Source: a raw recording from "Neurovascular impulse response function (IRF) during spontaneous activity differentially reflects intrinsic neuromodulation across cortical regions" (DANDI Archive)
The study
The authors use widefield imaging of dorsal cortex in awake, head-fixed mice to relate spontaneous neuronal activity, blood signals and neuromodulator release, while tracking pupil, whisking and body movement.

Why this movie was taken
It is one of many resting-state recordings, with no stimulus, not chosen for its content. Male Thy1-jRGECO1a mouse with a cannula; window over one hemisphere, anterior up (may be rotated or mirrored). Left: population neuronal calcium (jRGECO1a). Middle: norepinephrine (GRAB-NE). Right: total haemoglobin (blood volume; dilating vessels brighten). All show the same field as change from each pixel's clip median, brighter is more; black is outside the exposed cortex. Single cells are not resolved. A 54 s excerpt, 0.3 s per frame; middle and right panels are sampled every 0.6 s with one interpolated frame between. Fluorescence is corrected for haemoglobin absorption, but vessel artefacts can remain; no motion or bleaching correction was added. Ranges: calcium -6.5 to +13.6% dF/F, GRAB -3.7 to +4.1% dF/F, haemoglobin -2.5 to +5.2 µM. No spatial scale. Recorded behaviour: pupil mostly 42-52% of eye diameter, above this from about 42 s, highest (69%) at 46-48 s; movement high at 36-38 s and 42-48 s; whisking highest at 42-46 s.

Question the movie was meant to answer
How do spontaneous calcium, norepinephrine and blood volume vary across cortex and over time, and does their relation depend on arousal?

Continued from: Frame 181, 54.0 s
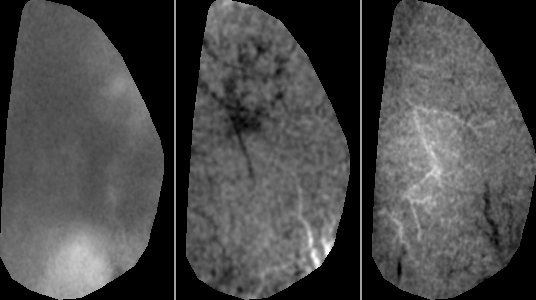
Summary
Pyramidal populations in this awake cortex alternate between hemisphere-wide activity and quiet, probably through recurrent and thalamocortical drive, while single areas switch on and off within those swings. Broad or posterolateral calcium surges appear at 4.8, 7.5, 9.0, 17.4, 19.2, 24.6 and 36.3 s, and most collapse within about a second. Arterioles usually dilate 0.6–0.9 s after activity and narrow after its withdrawal: the central tree fills at 5.4–6.0, 18.0–18.3, 38.4 and 54.0 s. Locally, lateral tissue fills at 35.4–36.0 s after its 34.8 s focus.

Movement accompanies broad activation at 37.5 s, before the pupil widens. From 42.3 s, movement, whisking and pupil dilation accompany intense sensorimotor activity, with bursts at 43.5–44.1, 45.3–46.2 and 47.7 s and the strongest arteriolar filling at 43.8–46.8 s. Probable veins fill later, peaking near 49.2 s. Calcium then collapses and arterioles narrow by 49.8 s before activity returns at 53.4 s. GRAB-NE has fast swings opposite to haemoglobin, largely unreadable as release, but also one slow elevation from 42.6 to 52.2 s that probably reports norepinephrine released with arousal.

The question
This movie answers partly. Calcium is spatially patchy and fast, whereas blood volume follows: over the whole clip the correlation peaks 0.6 s later (r about 0.76; about 0.8 centrally, 0.3 posterolaterally) and vessel architecture shapes it (17.4 to 18.3 s, 34.8 to 36.0 s, 53.4 to 54.0 s). In a quieter recording of the same mouse the match is weaker (about 0.5, near zero lag), so this relation is not fixed.

GRAB-NE is more uniform. Its fast swings often oppose haemoglobin (8.4, 32.4, 38.4 s), consistent with constriction, but vessels flip contrast (24.6, 43.2 s), and a control sensor blind to norepinephrine, in another mouse, shows similar flips and smaller swings of up to about 1.3% in 0.6 s. The slow elevation differs: it averages about 0.8% above median for nearly ten seconds, against 0.2% at most before 42 s, and persists while blood volume is high (46.2–48.6 s) and after movement stops with blood volume near median (49.2–52.2 s). The control sensor's slow level never exceeded 0.3% over the same span. It accompanies the pupil, as noradrenergic axons do in other mice [PMC5105162].

Coupling survives arousal, but its size seems to change by region. Filling starts late (43.8 s, after calcium rises at 42.3 s), then central haemoglobin reaches about twice what its earlier relation to calcium predicts, whereas posterior tissue averages about half, with one brief filling at 47.4 s. One large-pupil bout, combined with movement, cannot establish dependence on arousal.

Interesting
1. A rounded posterior area, probably visual, switches as a unit: suppressed at 21.6 and 49.2–51.3 s, dominant at 54.0 s. Shared thalamic drive could gate it. I am confident of the pattern, not its identity or cause. Retinotopic mapping and thalamic recording or silencing would test this.

2. The same medial arteriolar tree fills repeatedly even when calcium is strongest posterolaterally (17.4–18.3 s). Dilation may conduct along vessel walls, as sensory-evoked dilation spreads back to pial arteries in awake mice [PMC7481125], or the tree may serve broad moderate activity. Confidence is moderate in the pattern, low in conduction. Focal optogenetic stimulation with two-photon diameter imaging, with and without disrupted endothelial conduction, would separate these.

3. During arousal, central cortex overfills while posterior tissue fills only briefly after strong firing (46.5–48.0 s). Norepinephrine could constrict more where dilating drive is weaker, or central vessels could divert flow. Confidence is low: one bout, with vessel artefacts and venous blood included. Repeated bouts, flow imaging, adrenergic blockade and a ligand-insensitive GRAB control in the same mice would help.

